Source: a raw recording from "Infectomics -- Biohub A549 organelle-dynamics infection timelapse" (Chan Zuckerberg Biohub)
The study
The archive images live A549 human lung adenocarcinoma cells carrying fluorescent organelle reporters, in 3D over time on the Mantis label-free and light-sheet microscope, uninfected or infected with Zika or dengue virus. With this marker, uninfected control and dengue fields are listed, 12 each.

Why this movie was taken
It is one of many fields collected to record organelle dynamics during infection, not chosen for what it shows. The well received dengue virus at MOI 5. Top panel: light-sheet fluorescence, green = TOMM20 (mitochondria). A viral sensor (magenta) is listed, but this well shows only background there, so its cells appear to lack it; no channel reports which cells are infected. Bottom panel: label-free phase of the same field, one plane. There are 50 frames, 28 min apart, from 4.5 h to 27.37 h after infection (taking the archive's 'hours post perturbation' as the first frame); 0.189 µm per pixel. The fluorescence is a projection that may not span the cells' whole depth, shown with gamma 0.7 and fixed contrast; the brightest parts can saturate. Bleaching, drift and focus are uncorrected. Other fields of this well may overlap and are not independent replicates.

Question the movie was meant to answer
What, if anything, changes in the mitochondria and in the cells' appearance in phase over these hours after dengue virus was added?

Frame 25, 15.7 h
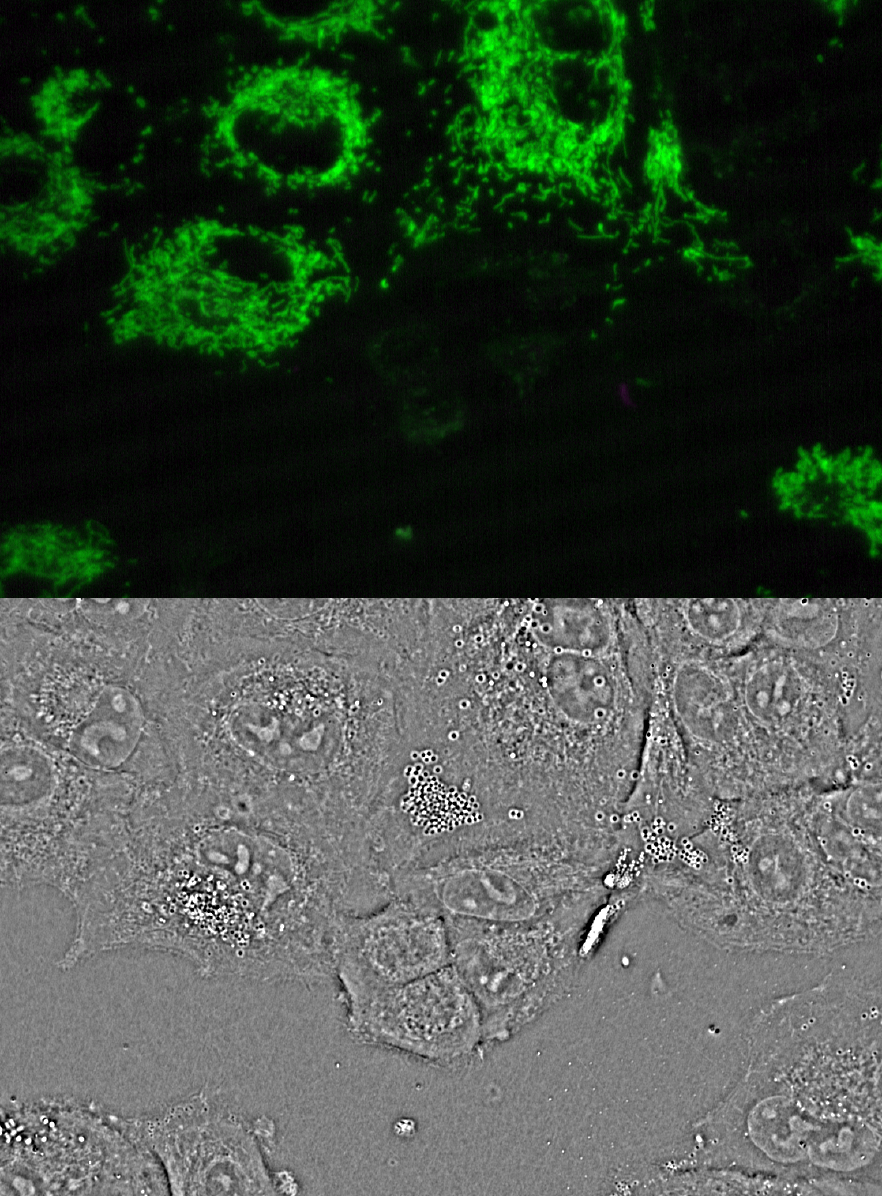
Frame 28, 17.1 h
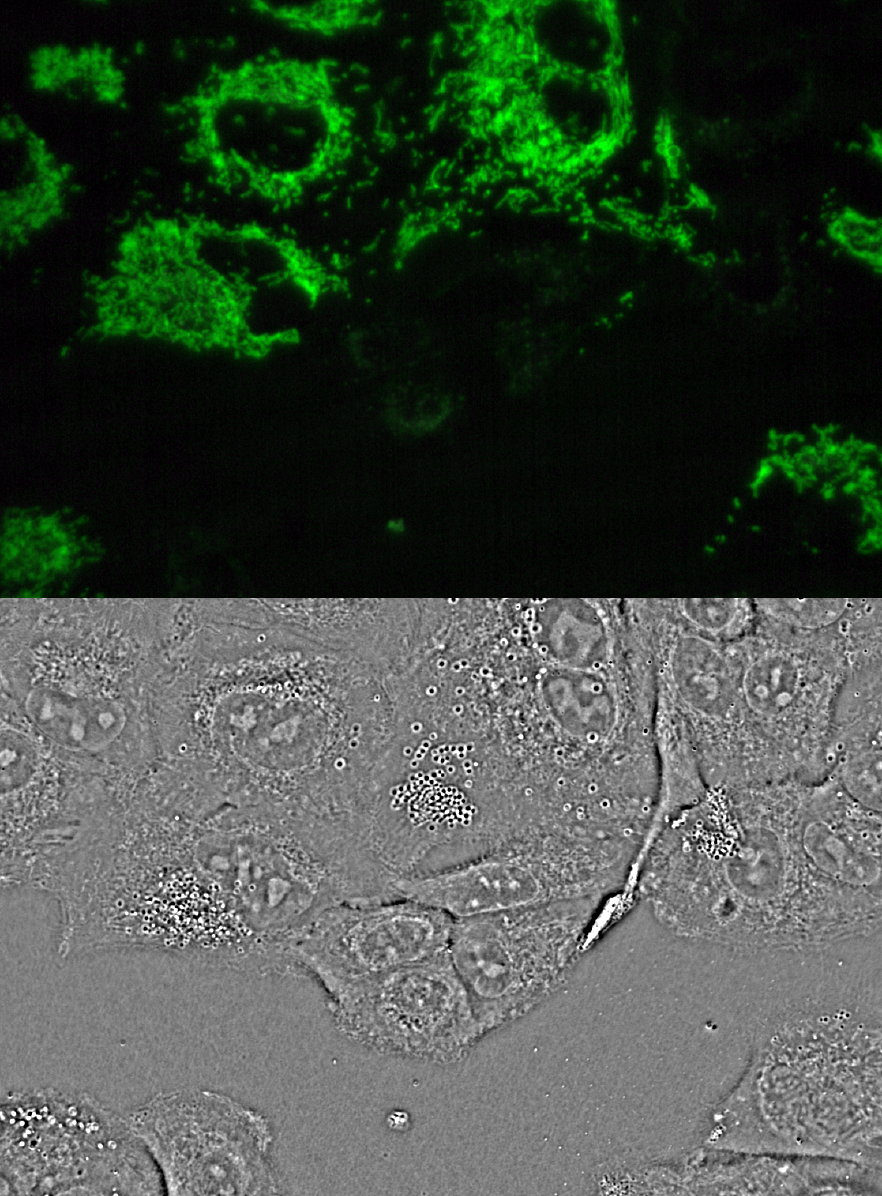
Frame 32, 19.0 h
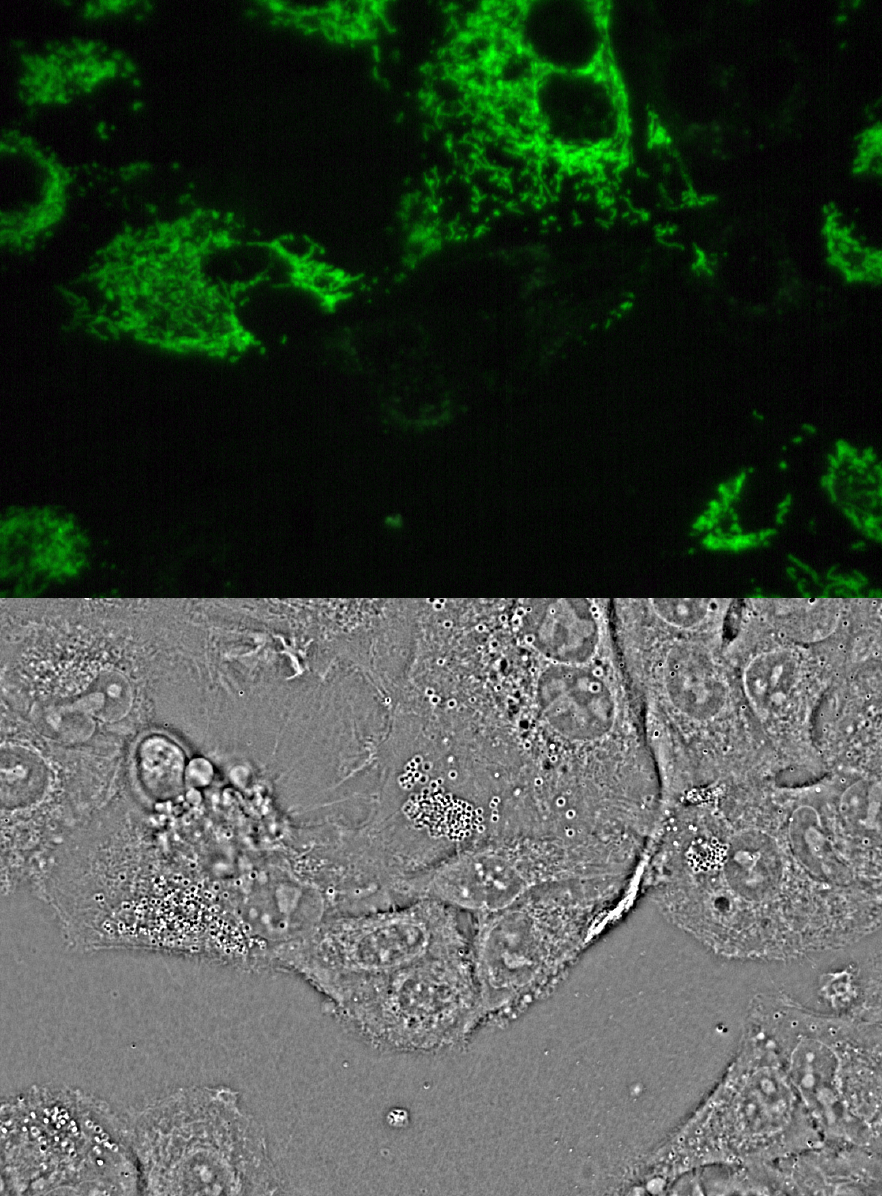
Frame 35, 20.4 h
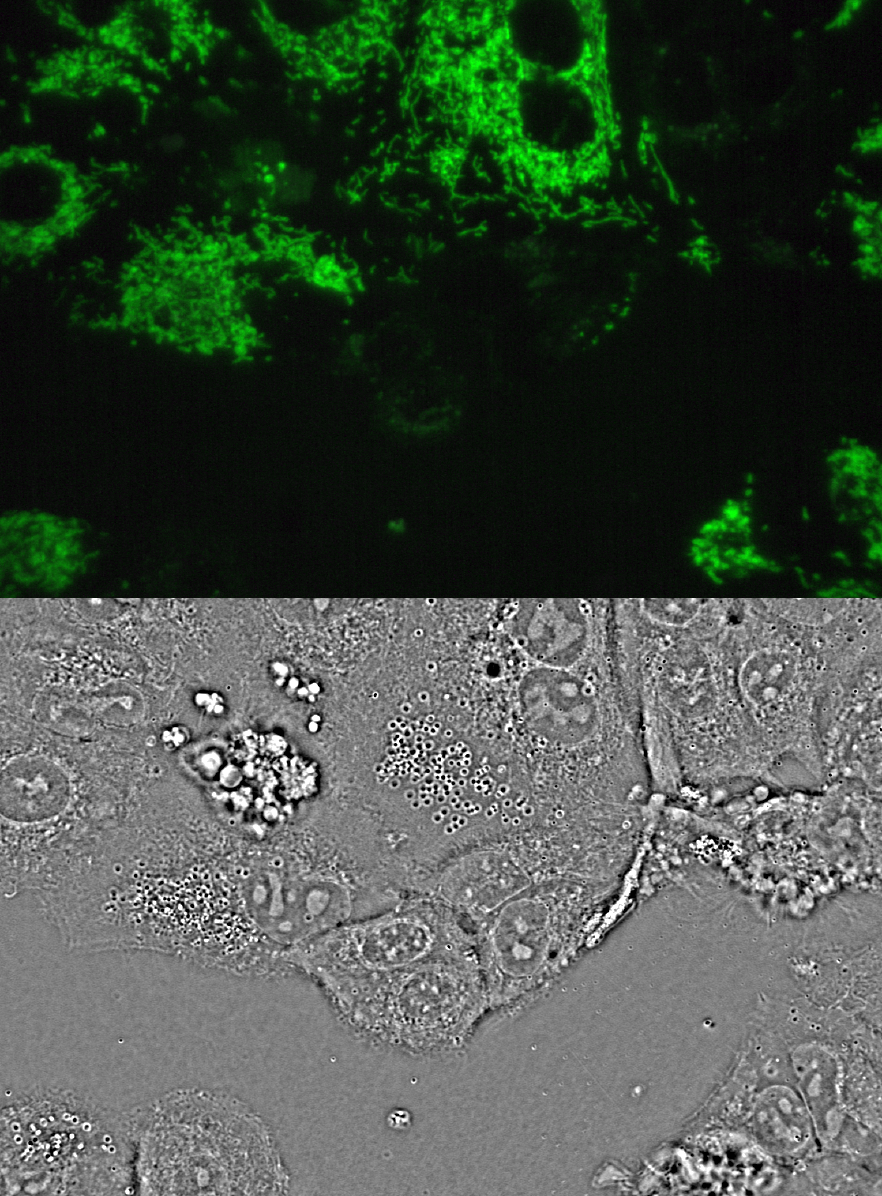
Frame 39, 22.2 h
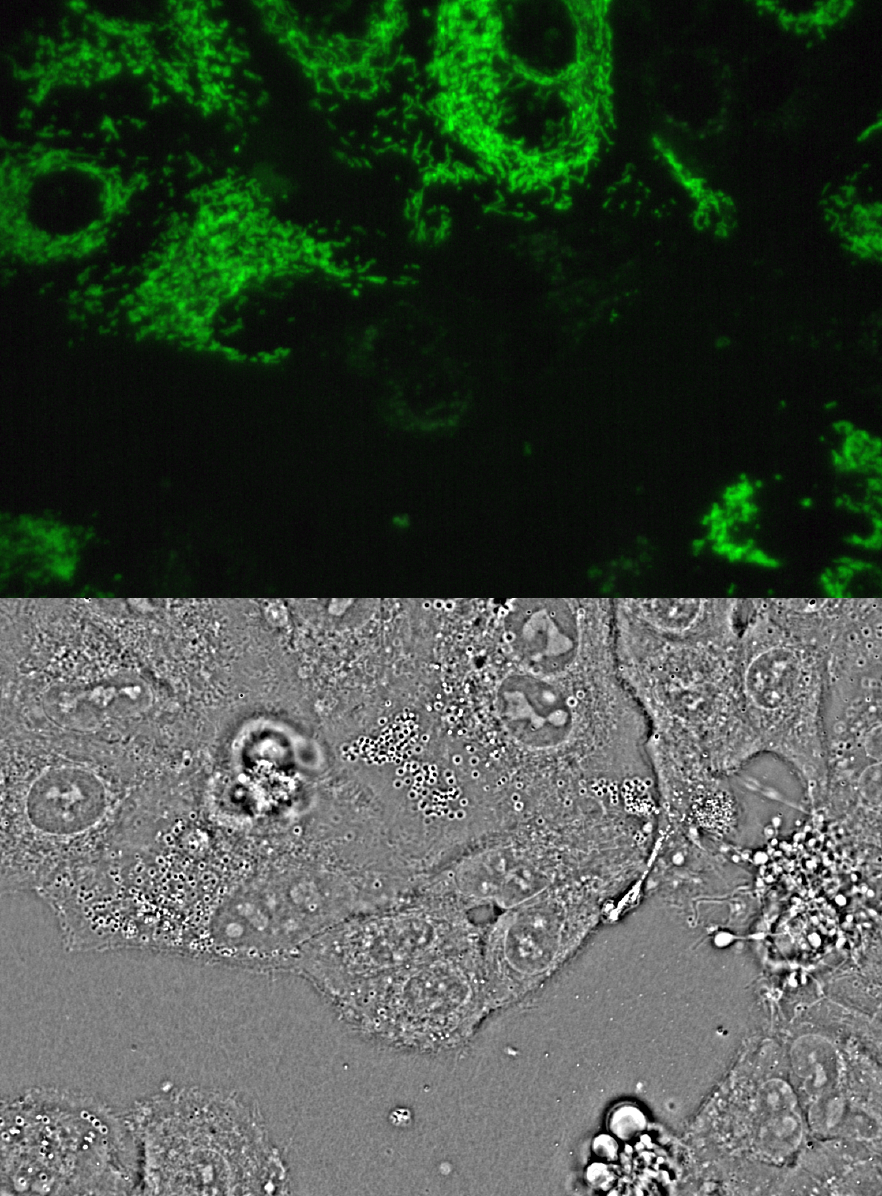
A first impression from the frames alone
A beaded row of mitochondria stays stranded in the thin tail for about 7 h, then disappears around tail detachment. Seen: from about 14.8 h a row of short, separate TOMM20-labelled pieces lies along the line of the refractile tail, well away from the cell's other mitochondria. The row persists to about 21.8-22.2 h, is almost gone by 22.7 h, and the tail has detached by 23.2 h. The notes follow the tail in phase but not this row. Established: migrating cells can leave mitochondria in retraction fibres and migrasomes (mitocytosis). Inference: the pieces may be trapped by the narrow calibre, actively discarded, degraded locally or taken up by the front cell. They could also be recovered between frames, or belong to a thin process of the binucleate cell.

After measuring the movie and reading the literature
Mitochondria linger in a cell's thin tail
In one cell, in a well that received dengue virus, a handful of mitochondria sat inside a long thin tail, mostly separated from the rest, for about four to five hours, and then most of their light was lost within about an hour and a half as the tail began to pull in; where they went could not be determined.

What could not be tested comes first: which membrane encloses the pieces, and where they went. There is no membrane marker, frames are 28 min apart, and the cell body is too bright to show a gain. This is one tail in one cell.

The row of mitochondria is real. A narrow cell with a droplet-rich lower end thins into a bright refractile tail along the flank of the front cells. Single mitochondria enter from the cell's taper at 13.8-14.3 h, and at 15.2-16.2 h a broken strand still joins them to the body. From about 17 h they form a mostly isolated group of 5-14 peaks. Between 16.6 and 21.3 h, 56-96% of bright pixels lie in the phase-bright tail, against 0-40% with the mask shifted; in the three frames before and at 21.8 h overlap is only 2-42%. Distal signal is steady from 16.2 to 20.8 h (1,365-1,983), then 889, 295, 219, 123 and 4. Other mitochondria do not dim, so bleaching is not the cause. The isolated stage is 4-5 h, not 7 h, and pieces occasionally appear in the gap.

The ending is mixed. At 22.2 h a few spots remain in the shortening tail, at 22.7 h in the bulb nearer the body with a strand from the body meeting the tail, and at 23.2 h all are gone with none on bare substrate. This fits partial return. But most signal was lost before full withdrawal, and remaining spots became smaller rather than blurred, which does not favour simple defocus. Signal in the dim front cells dips as the tail fades and then rises, by an amount similar to the loss, although to about the level of earlier hours. Transfer, local degradation and departure from the imaged depth therefore remain open.

No equivalent was found in four other movies. An all-frame detector that recovers this row found 31 other isolated groups lasting five frames or more, 19 of them in two uninfected fields, none on a refractile tail to the same degree. Isolated mitochondrial groups are thus ordinary; a row held in such a tail was seen once. No channel shows whether this cell was infected.

The record has no paper. The nearest idea opened is mitocytosis, which concerns mitochondria that leave the cell; shedding is not shown here. Delayed tail retraction is known. I judge this most likely an ordinary consequence of a long-attached tail, worth repeating only with faster imaging, a membrane marker and TSPAN4.

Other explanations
1. Transfer to, or uptake by, a front cell; or discard in a fragment/migrasome. About 20%. For: a separate bulb at the tail tip in f36-38 holds one or two spots; front-cell signal above threshold is 745-1,070 at f35-39 and 979-1,775 at f40-45, a gain similar in size to the loss. Against: the same measure was already 929-1,555 at f26-34 and total front signal after (4,042-4,967) does not exceed the earlier 4,571-5,846; cells move through the fixed box; no bright piece is seen there at f41. My earlier small-box test (no rise) fell in the wrong place and does not count. Not excluded.

2. Local degradation or loss of TOMM20 in the tail, about 15%. For: signal falls before withdrawal. Remaining spots are also smaller (half-maximum area 17-25 px at f37-39 against 19-49.5 in f26-36). Untested directly.

3. Loss from the projection, as the tail lifts, about 15%. The projection may not span the full depth. Against simple defocus: spots shrink rather than blur. Complete departure from the imaged depth is not excluded.

4. Pieces belong to the binucleate cell or lie in the front cell throughout, about 5%. One-plane phase cannot settle the enclosing membrane.

5. Drift, bleaching or fluorescent debris, under 1%: the row persists, is punctate and follows the tail.

A dengue effect is not testable: one cell, no infection reporter.

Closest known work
Nearest opened: PMC9786993 (keyword passages), a review of migrasomes describing mitocytosis, in which damaged mitochondria are carried to the cell edge and left in migrasomes on retraction fibres. Same: mitochondrial pieces at the trailing end of a cell. Different: there they leave the cell; here they sit in a thick refractile tail that withdraws, and shedding is not shown. What is left as new is only the time course of one tail's mitochondria through its withdrawal.

PMC12510583 (passages): virus-induced migrasomes, said to carry damaged mitochondria; its component list names VACV, CHIKV, SARS-CoV-2 and HSV-2. The passages shown did not mention dengue; the whole article was not read.

PMC12226421 (passages): migrasomes with mitochondria isolated from HUVECs and internalised by HUVECs. Uptake here is not shown.

PMC3522597 (passages): delayed tail retraction in CD82-expressing prostate cancer cells. Same: persistent long tails. None of the passages shown mentions mitochondria.

PMC6041267 (not opened; abstract only): mitochondrial trafficking toward the periphery in invading cells.

No paper found follows mitochondria in a persistent tail through its retraction, but only ten title-and-abstract searches were made.

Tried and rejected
The first kymograph line missed the tail after f26 and is discarded; a check replaces it. The mask sums in a check were set aside: they cut off at a fixed height and follow the wrong object from f40. The first drift reference moves late in the movie (d1 against d2). The phase line detector picks mostly cell edges and debris, so its counts were not used; a check replaces it. The statement in my first draft that the front cell does not brighten is withdrawn: the larger box shows a dip and a rise. The bright-cell reference for spot size (66-128 px) is crowded and is not a valid comparison; only tail spots over time were compared.

